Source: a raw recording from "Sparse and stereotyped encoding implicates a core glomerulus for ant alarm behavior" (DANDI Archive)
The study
The authors image odour-evoked calcium in the antennal lobe, the brain's first smell centre, of living clonal raider ants (Ooceraea biroi). They ask how alarm pheromones are represented across glomeruli and how alike this is between individuals. Ants were given alarm pheromones, general odorants or paraffin oil (negative control).

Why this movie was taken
It is one trial of that collection, not chosen for what it shows. A worker (97-104 days adult; ObirOrco-QF2, 15xQUAS-GCaMP6s, ie1-DsRed) received 3% 4-methyl-3-heptanone, an alarm pheromone, from 2.3 to 7.3 s. GCaMP6s in olfactory sensory neuron axons brightens as calcium rises. Right antennal lobe; up is lateral, right anterior, though the picture may be rotated or mirrored. Left: fluorescence, dim planes brightened. Right: rise over the first two volumes, black 0% or less, white +150%; falls are not shown. Both are maximum projections of 8 planes (35-140 µm deep, 15 µm apart), so depth is lost and activity between planes may be missed. 40 volumes, about 1.2 s apart, 0-47.18 s; 0.385 µm per pixel. Sideways shifts were corrected; other movement or depth drift can cause speckle, patches or bright edges on the right. Bleaching is uncorrected.

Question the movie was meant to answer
Does calcium in the antennal lobe change around the odour pulse, and if so where, when and for how long?

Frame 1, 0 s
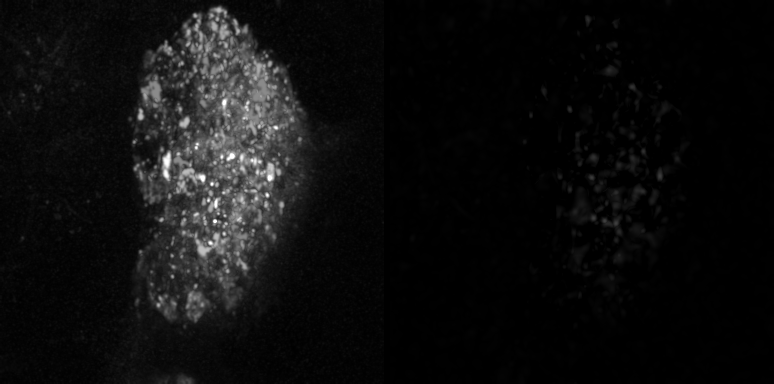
The right antennal lobe is at rest before the odour pulse, its sensory axons holding only baseline calcium. Olfactory sensory neurons keep their cell bodies in the antenna and send axons here, where they end in glomeruli. In insects generally, axons from neurons sharing a receptor converge on the same glomerulus, and clonal raider ants have about 500 of these. Odour binding opens receptor-Orco channels, spikes travel down the axons, and calcium enters the terminals to drive transmitter release onto projection neurons and local interneurons. GCaMP6s is expressed only in the Orco-positive sensory neurons, so it reports the input to the lobe and not the lobe's output.

Labelled axons fill the elongated lobe with a patchy, granular neuropil, and its probably medial end forms a partly separate cluster. The bright grains are there before any odour, so they probably reflect dense indicator or high resting fluorescence and do not show a response. The rise map holds only faint, scattered specks, as expected for a volume that helps define its own baseline; these look like noise or slight motion. The pulse at 2.3 s will test whether 4-methyl-3-heptanone recruits a few glomeruli or many, and how long their calcium stays raised.

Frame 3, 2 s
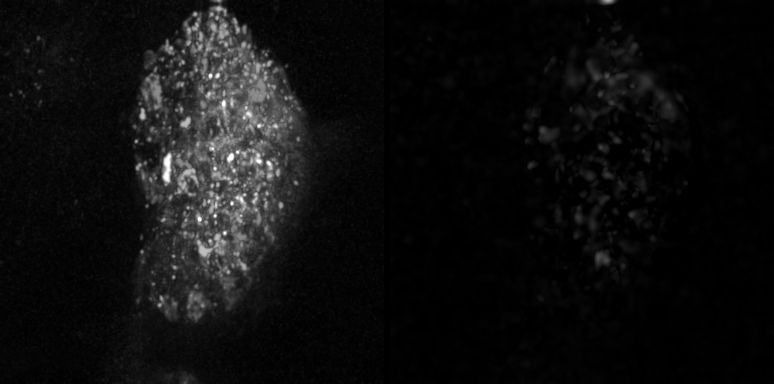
The sensory axons show no convincing odour response yet. This volume falls at about 2.4 s, right at valve opening, so the pheromone has had little or no time to reach the antenna, bind receptors and drive enough spikes for slow-responding GCaMP6s to brighten. The rise map has strengthened slightly, with faint blurred patches toward the lateral end and a few small spots elsewhere. These weak signals change place from one volume to the next instead of building up in the same glomeruli, which fits noise and small tissue movement better than calcium entry.

Some resting grains also change brightness or drop out, as expected if the brain shifts slightly in depth. The one strong rise sits at the image border just beyond the lobe's lateral tip. It could be labelled axons becoming active, but tissue moving into view is at least as likely. A real response should persist and grow in the same places over the next volumes.

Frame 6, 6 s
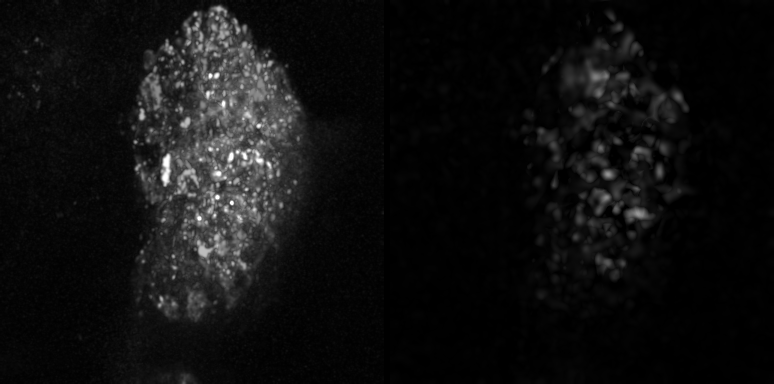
Calcium is probably starting to rise in a few sensory axon terminals, on top of slow tissue drift that explains much of the other change. About 3.7 s into the pulse, a compact site in the anterior half of the lobe, toward its medial end, has climbed from under 20% at 4 s to about 70%. A pair of small sites lateral to it also begins to brighten at 6 s, in the fluorescence as well as the rise map. Receptors activated by 4-methyl-3-heptanone would produce such local rises, because axons sharing a receptor converge on one glomerulus, and a start some seconds after valve opening leaves time for odour delivery and slow GCaMP6s.

No site clearly dominates yet, and other rises of similar strength fit drift better. Patches near the lateral end were already faintly present at valve opening and then grew in place, and crescents and slivers line the anterior and posterior margins. The border signal beyond the lateral tip has vanished during the pulse, making it an unlikely odour response. True calcium entry should decay after the odour ends at 7.3 s, whereas a depth shift would probably persist.

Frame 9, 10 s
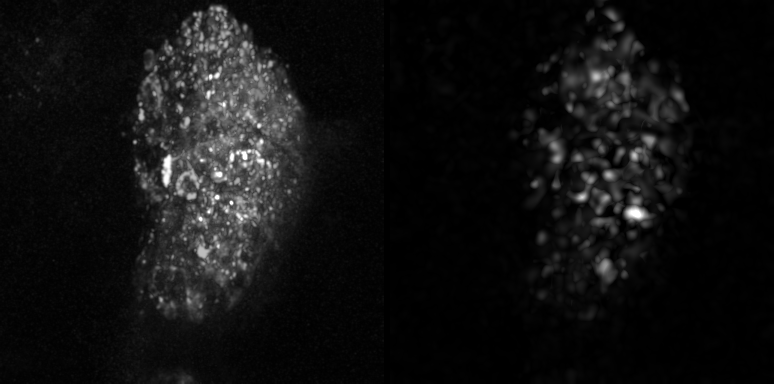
The sensory axons probably now carry odour-driven calcium at a few compact sites. The anterior site toward the medial end passes 115% by 7 s and reaches the top of the rise map, about 150%, by 10 s, while the pair of small sites lateral to it climbs to about 75-85%. The fluorescence itself brightens at all three. The volume at 8 s separates them from the rest: most of the lobe dims, and a rounded patch nearer the medial end falls from about 60% to 20%, yet these three keep rising. A depth shift that lowers the other rises would have to raise just these sites, whereas axons sharing a receptor for 4-methyl-3-heptanone would do so readily. The same places brighten in another trial of this odour on the same ant, which supports a response. A peak 2-3 s after the pulse fits slow GCaMP6s and perhaps lingering odour.

Elsewhere, movement fits better. Many scattered patches are stronger at 10 s than during the pulse, the rounded medial patch goes and returns, and the border signal beyond the lateral tip flickers back at 8 s. Ring-like outlines sharpen in the fluorescence as other grains dim, suggesting that the tissue is shifting in depth.

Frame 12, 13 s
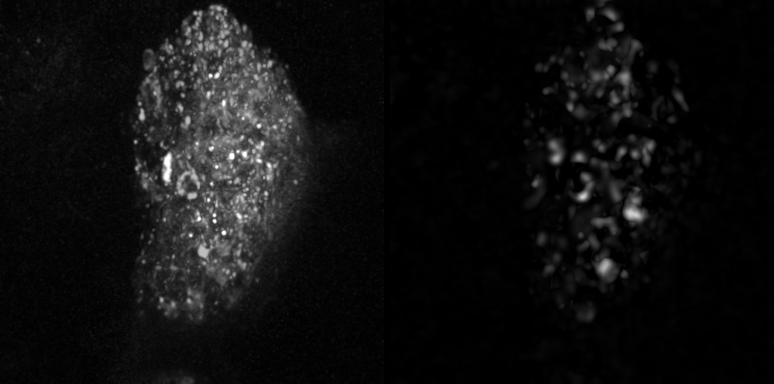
Calcium stays high at the likely responding axons for several seconds after the odour, until tissue movement interrupts the view. From 10 to 12 s the anterior site remains at the top of the rise map, so a small early fall there could be hidden. In the lateral pair, the more lateral spot has already slipped from about 75% to 50%, and its fluorescence falls too, while the rounded medial patch strengthens slightly. Clearance of calcium may therefore be starting at one site; lingering odour or continued firing could hold up the others.

Then, within the single volume at 13 s, many patches across the lobe weaken together, mostly in the lateral and anterior parts, while different resting grains appear in the fluorescence. The anterior site and the pair dim as well, and the anterior site changes shape, so their drop in this volume cannot be read as calcium leaving terminals. A crescent sharpens along the edge of a ring-shaped structure, as expected from displacement. The rounded medial patch persists through this jump, but its earlier coming and going favours caution.

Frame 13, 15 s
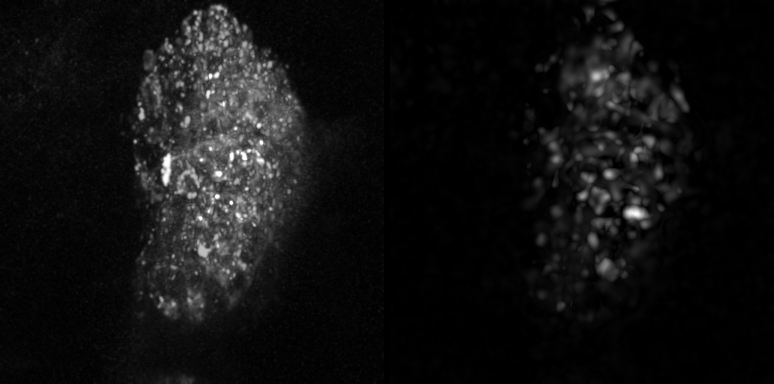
The brain slips back, and the likely odour-responding axons come back with it at slightly lower calcium, about 7 s after the odour ended. The anterior site is bright and compact again, at about 130% instead of the 145% or more seen before the jump, and the pair lateral to it returns at about 60-70%. Terminals refilling without a new pulse are unlikely, whereas a glomerulus slipping out of a plane and back would give the same rebound. The dip at 13 s was therefore not recovery, but the lower return fits the start of a slow decay.

Movement also fits the ring-shaped structure, which now appears as an incomplete arc in the fluorescence while its crescent of apparent rise breaks up into separate patches. Toward the lateral end, a smoother, broader rise spreads between the grains. Widespread axon activity could do this, but denser neuropil shifting into the planes is more likely so late. The rounded patch nearer the medial end persists but is weaker, so its signal cannot be assigned to calcium or movement from this volume alone.

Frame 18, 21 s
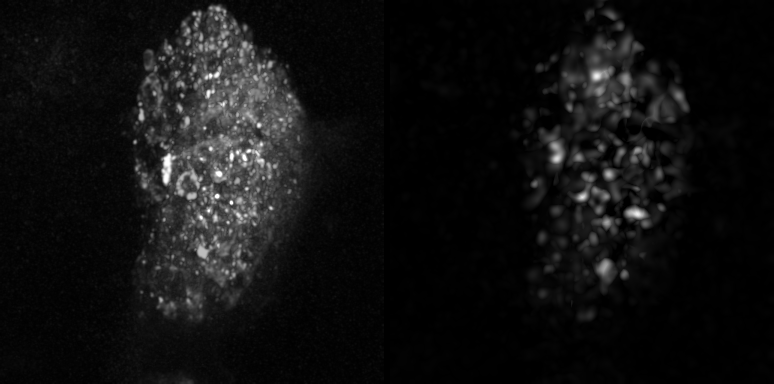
Calcium is slowly falling in the likely odour-responding axons while the rest of the rise pattern holds. From 16 to 21 s the brain keeps nearly the same position, yet the anterior site declines from about 135% to 115%. In the pair lateral to it, one spot drops to about 50% and the other to below 20%. Over the same period the lateral patch stays near its earlier strength and the rounded medial patch is slightly stronger than at 15 s, so a general loss of signal does not explain the fall. A decay this slow outlasts GCaMP6s unbinding and suggests lingering odour or continued firing; in fly sensory axons, some odour responses also outlast the pulse (PMC5960692).

Elsewhere the plateau fits a brain resting at a new depth. A site at the posterior margin strengthens, mainly by 18 s, beside the brightest resting structure, where a slight displacement would produce a large apparent rise. The ring-shaped structure closes into a fuller outline, which fits slow drift. A new compact rise also appears in the middle of the lobe at 18-19 s, growing from about 30% to 75%. It begins over 10 s after the odour, so spontaneous calcium or drift is more likely than a direct response.

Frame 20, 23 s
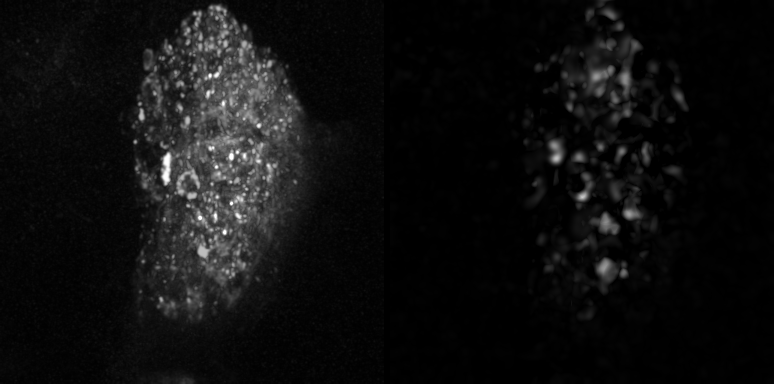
The brain shifts back to a position like that at 13 s, and the comparison shows that calcium has fallen in the likely odour-responding axons. The pattern weakens a little from 21 to 22 s. Then, within one volume, many patches in the middle and anterior parts of the lobe dim together, different resting grains appear in the fluorescence, and the crescent beside the ring-shaped structure re-forms. Many glomeruli ending their activity at once is unlikely, so displacement explains the jump itself.

Because the resting anatomy closely matches that at 13 s, the two volumes can be compared. The anterior site stood near 105% then and is now only about 55%, and the pair lateral to it has fallen from about 25-45% to 15% or less. The crescent and the rounded medial patch are almost as strong as before, and the posterior-margin site is not weaker. A selective loss at one position is what slow clearance of odour-driven calcium would give, now almost 16 s after the pulse. Recurrent movement of the gut or muscles near the brain could cause the jumps, although the movie does not show the source.

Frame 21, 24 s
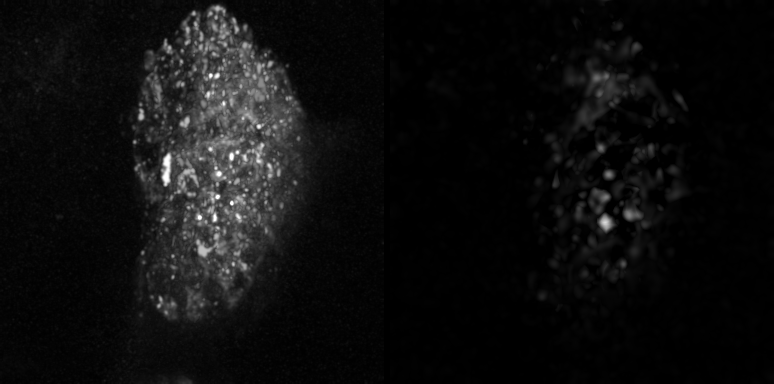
The antennal lobe probably moves further in depth, and apparent calcium rises vanish from many sensory-axon sites within one volume. The rounded patch nearer the medial end, which survived the previous jumps, is almost gone, as is the site at the posterior margin. Calcium pumps and slow indicator unbinding would hardly clear such separate glomeruli together, almost 17 s after the odour. The medial patch's earlier persistence is therefore poor evidence for calcium.

Meanwhile, the rise in the middle of the lobe becomes compact and brighter, reaching nearly 100%. A patch just lateral to it, present through the plateau and lost at 23 s, is back. Bright grains lie at some of these places in the fluorescence, while the ring-shaped structure breaks up and its crescent disappears. Tissue exchange between planes explains gains and losses together, although the middle rise could include late local firing. The anterior site remains but is weaker, near 45%, so the map has not simply returned to baseline.

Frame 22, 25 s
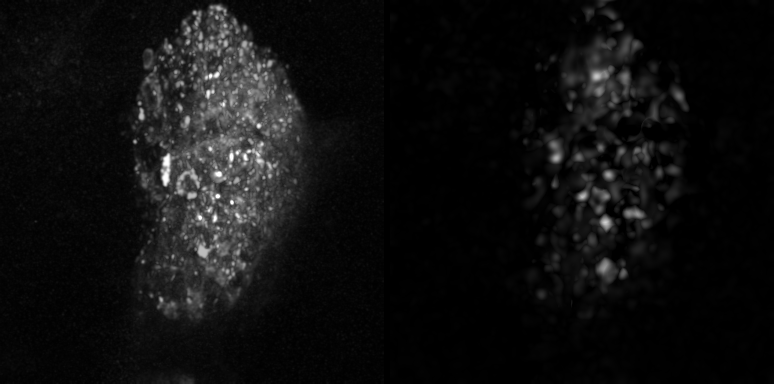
The brain has probably slipped most of the way back, and the likely odour-responding axons return with less calcium than before. Within one volume, about 18 s after the odour ended, the rounded patch near the medial end, the lateral patch and the site at the posterior margin all regain about the strength they had at 22 s. The ring-shaped structure also re-forms in the fluorescence, which calcium entry alone would not readily explain. The loss at 24 s was therefore mostly displacement, and a fresh burst of firing would be unlikely to restore the same separate sites along with resting anatomy.

The anterior site is the exception. It reappears elongated and at only about 70%, against about 95% at 22 s and 115% at 21 s. This weaker return fits continued slow clearance, although a slightly different depth or tilt could contribute. The compact rise in the middle of the lobe and the patches just lateral to it persist, so local spontaneous calcium in the middle site cannot be excluded.

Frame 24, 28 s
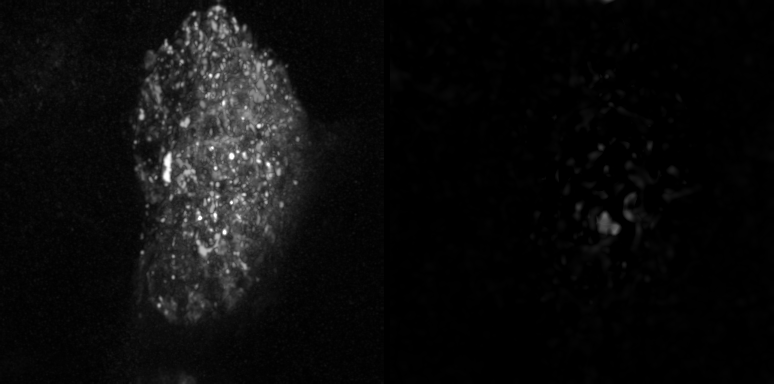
The brain has probably moved back close to its starting depth, and with it almost all of the apparent calcium rise in the sensory axons vanishes. The pattern holds from 25 to 27 s, then at 28 s, nearly 21 s after the odour ended, the lateral patch, the posterior-margin site and the rounded medial patch disappear within one volume. Terminals clearing calcium would fade over several volumes, whereas here resting grains rearrange and the ring-shaped structure breaks up. The border signal beyond the lateral tip, seen at 2 s and 8 s, also faintly returns. The map hides falls, however, so its darkness alone does not prove a return to baseline.

The compact rise in the middle of the lobe survives and becomes two-lobed, with bright grains there in the fluorescence. Late calcium in one or two glomeruli is possible. The anterior site shrinks to a crescent beside it; part of that drop must be displacement, because it held near 70% one volume earlier. Most of the widespread plateau was therefore probably movement, but the slow decline already seen at the anterior site and its lateral pair is not explained by it.

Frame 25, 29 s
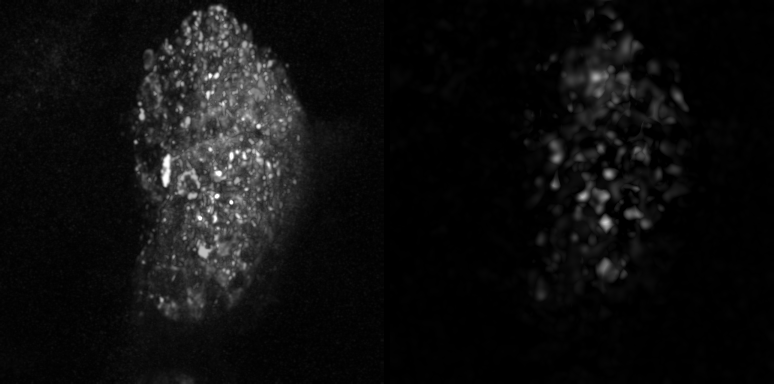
The antennal lobe probably slips away from its starting depth again, bringing back the apparent calcium rises in many sensory-axon sites within one volume. Almost 22 s after the odour ended, the lateral patch, the posterior-margin site and the rounded medial patch reappear together, close to where they were before 28 s. The ring-shaped structure re-forms in the fluorescence as well, and the border signal beyond the lateral tip disappears. Terminals can fill with calcium this fast, but a spontaneous burst would hardly restore the same scattered sites and resting anatomy together. The near-dark map at 28 s was therefore a brief excursion, not recovery.

The compact rise in the middle of the lobe persists but loses its two-lobed shape, and the two patches lateral to it are bright again. The crescent left from the strongest anterior site becomes a short, double patch. These shape changes suggest different slices of bright neuropil, though late local calcium in the middle site remains possible.

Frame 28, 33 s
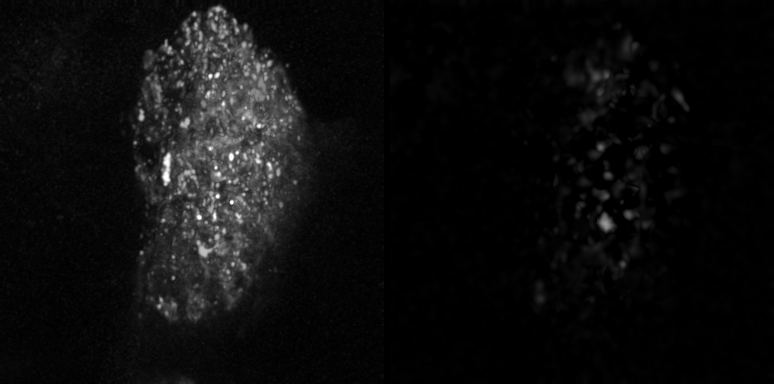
The brain probably passes through two more positions, so apparent calcium rises across the sensory axons first rearrange and then mostly vanish, about 25 s after the odour ended. Many patches strengthen together at 30 s, and the lateral and medial ones are as strong as at 27 s, but the anterior site reaches only about 55%, against 70% then. At 31 s the anterior patches dim, while the posterior-margin site stays bright and a crescent sharpens beside the ring-shaped structure, much as at 13 and 23 s. In that position the anterior site has gone from about 105% to 55% to 25%, a slow decay that the crescent does not share. By 33 s the posterior-margin site and rounded medial patch are nearly gone and the ring breaks up, as at 24 and 28 s.

The compact rise in the middle of the lobe becomes irregular at 31 s, then regains its compact shape at 33 s, so its shape depends on position. Its strength, however, is lower than in the matching volumes at 23 and 24 s, which leaves a late, fading local calcium rise possible. A weak, diffuse lateral rise and an anterior-margin sliver remain, so the darker map shows neither full realignment nor clean recovery across the lobe.

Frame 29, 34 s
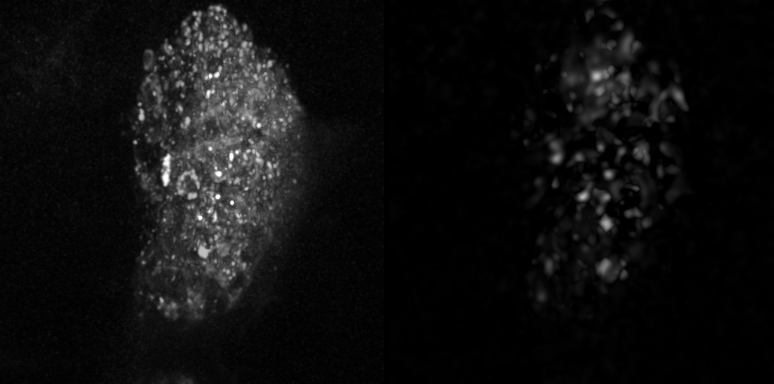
The antennal lobe probably slips back to the displaced position it held at 25 and 29 s, so apparent calcium rises reappear across many sensory-axon sites within one volume, almost 27 s after the odour ended. The rounded medial patch and the posterior-margin site return in their former places, the lateral patch brightens, and the ring-shaped structure closes again in the fluorescence. A rise beside its medial edge strengthens at the same time, as expected if bright resting neuropil enters the sampled planes. New firing could refill terminals this fast, but would not readily rebuild that resting outline.

The anterior site returns only weakly, at about 30% against 50-70% at the same position from 25 to 29 s, so its calcium has probably continued to clear. At the anterior margin, the sliver extends into a hooked edge, also favouring displacement. The compact middle rise stays in place but becomes smaller while most neighbours strengthen. Its persistence across both positions leaves weak local calcium possible, though its late start gives no clear link to the pheromone pulse. The darkness at 33 s was again a temporary excursion for the lobe as a whole.

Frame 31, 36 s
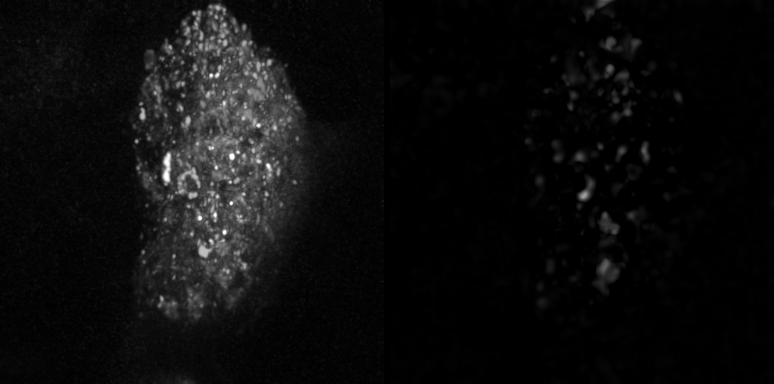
The brain probably slips once more, so the apparent calcium rises fall across most sensory-axon sites almost 29 s after the odour ended. The pattern barely changes from 34 to 35 s, then the lateral patch, the posterior-margin site and many anterior sites dim together within one volume. Terminals clearing calcium would lose signal over several volumes, without the different resting grains that now appear in the middle of the lobe.

The new state resembles those at 13, 23 and 31 s: a crescent sharpens beside the ring-shaped structure, which stays intact, and the rounded medial patch survives. The hooked anterior edge shrinks to a sliver, while an angular rise strengthens at the border by the lateral tip, both consistent with displacement. In this position the anterior site is now only about 15%, down from about 25% at 31 s and 55% at 23 s, so little of its pulse-linked rise remains.

The compact middle rise becomes irregular again, as at 31 s, and is weaker. Its shape follows position, but its gradual weakening does not, so a fading local calcium rise there stays possible. The lobe-wide dimming itself is poor evidence for recovery from the pheromone.

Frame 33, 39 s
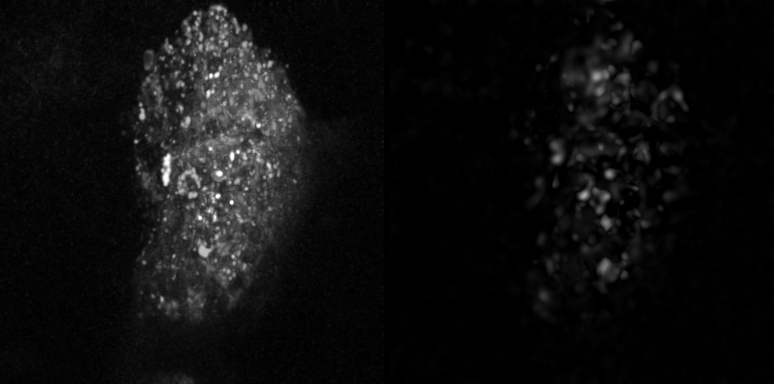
The brain probably slips back toward the displaced position seen at 25, 29 and 34 s, so apparent calcium rises return across many sensory-axon sites about 30 s after the odour ended. By 38 s, within one volume, the lateral patch, the posterior-margin site and the hooked anterior edge reappear together, while the border signal beyond the lateral tip disappears. A spontaneous burst could fill terminals this fast, but it would hardly switch the same set of sites on and off repeatedly.

From 38 to 39 s the sites hold or strengthen slightly, and a diffuse band of rise develops across the middle of the lobe. Paler, smoother neuropil appears there in the fluorescence too, probably as different tissue enters the sampled planes. The crescent beside the ring-shaped structure breaks into separate patches, and the middle rise becomes compact again, once more following position rather than the pulse. The rounded medial patch stays through both states, but its loss at 24, 28 and 33 s still makes it poor evidence for lasting calcium.

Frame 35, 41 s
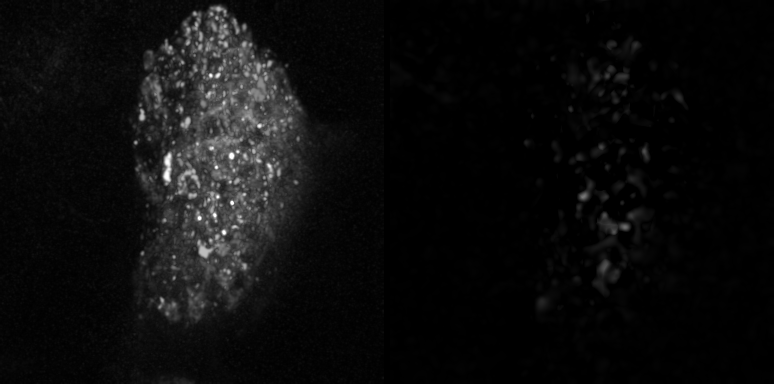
The brain probably slips again, so apparent calcium rises dim across most sensory-axon sites almost 34 s after the odour ended. The pattern barely changes from 39 to 40 s. Within the next volume, the lateral patch and posterior-margin site fade together, and the hooked anterior edge shrinks to a faint sliver. Calcium pumps and indicator unbinding would be expected to clear terminals over several volumes, without the different resting grains that now appear in the middle of the lobe.

The new position resembles that at 36 s: the ring-shaped structure stays visible, the rise beside it narrows to a short curved patch, and the compact middle rise becomes irregular. The match is incomplete, because the angular rise near the lateral tip does not clearly return. The rounded medial patch survives but turns uneven, as if a different slice of neuropil were sampled. This late dimming therefore says little about when any pheromone response ended.

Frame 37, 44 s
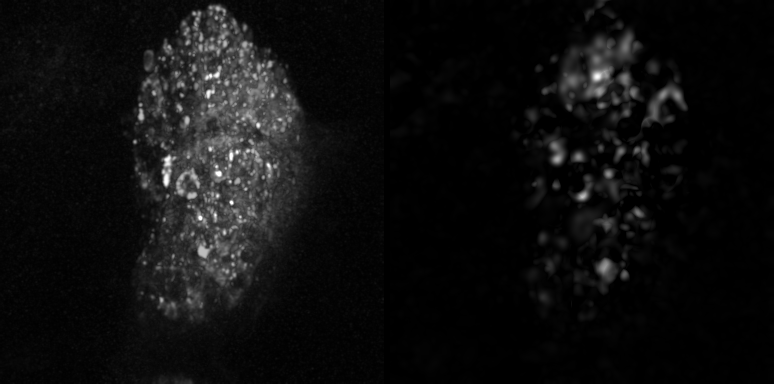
The brain probably slips back toward the displaced position in two steps, so apparent calcium rises return across many sensory-axon sites, about 36 s after the odour ended. At 42 s the lateral patch and hooked anterior edge strengthen while the ring-shaped structure is still an incomplete arc. By 44 s the ring closes, a crescent brightens along its medial edge, and the lateral patch, hooked edge, posterior-margin site and rounded medial patch all grow stronger. A rise over two volumes would also suit axons filling with calcium, but new firing, unlikely without a pulse, would not rebuild resting outlines or add the thin curved edge that appears at the lateral tip.

The match to 34 and 39 s is incomplete: the middle rise sharpens at 42 s, then weakens to a small star-shaped remnant. My earlier link between its compact shape and this position was therefore too simple; the tissue may now sit at a new depth or tilt.

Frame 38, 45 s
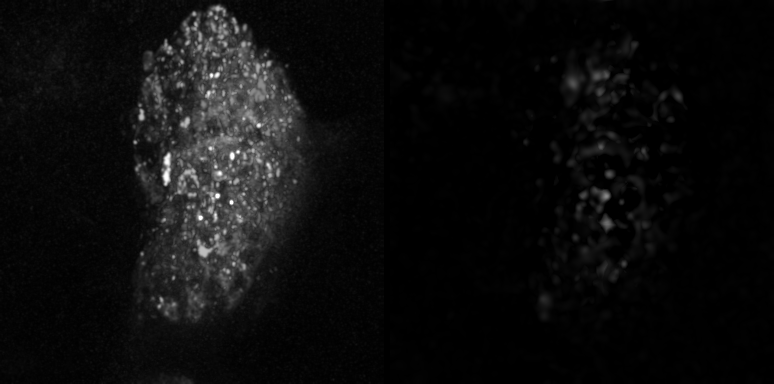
The brain probably slips back toward the position seen at 24, 28 and 33 s, so the apparent calcium rises collapse across most sensory-axon sites within one volume, almost 38 s after the odour ended. Most of the lateral patch fades, the hooked anterior edge thins to a faint outline, and the posterior-margin site and rounded medial patch are nearly gone. Terminals clearing calcium could dim, but that alone would not open the ring-shaped structure into an arch in the fluorescence or erase the crescent beside it.

One place does not follow. At the posterior side of the lateral patch, a smooth rise that strengthened at 44 s stays near 40%, about three times its level in the matching volumes at 24 and 33 s. Local calcium may be rising there late, without a new pulse. Other gains favour displacement: a curved band of rise appears across the middle of the lobe along a matching band of neuropil, and small patches brighten just lateral to the middle rise. The middle rise itself holds and becomes compact. The darker map is therefore poor evidence of late recovery; the anterior site had already fallen close to baseline before this jump.

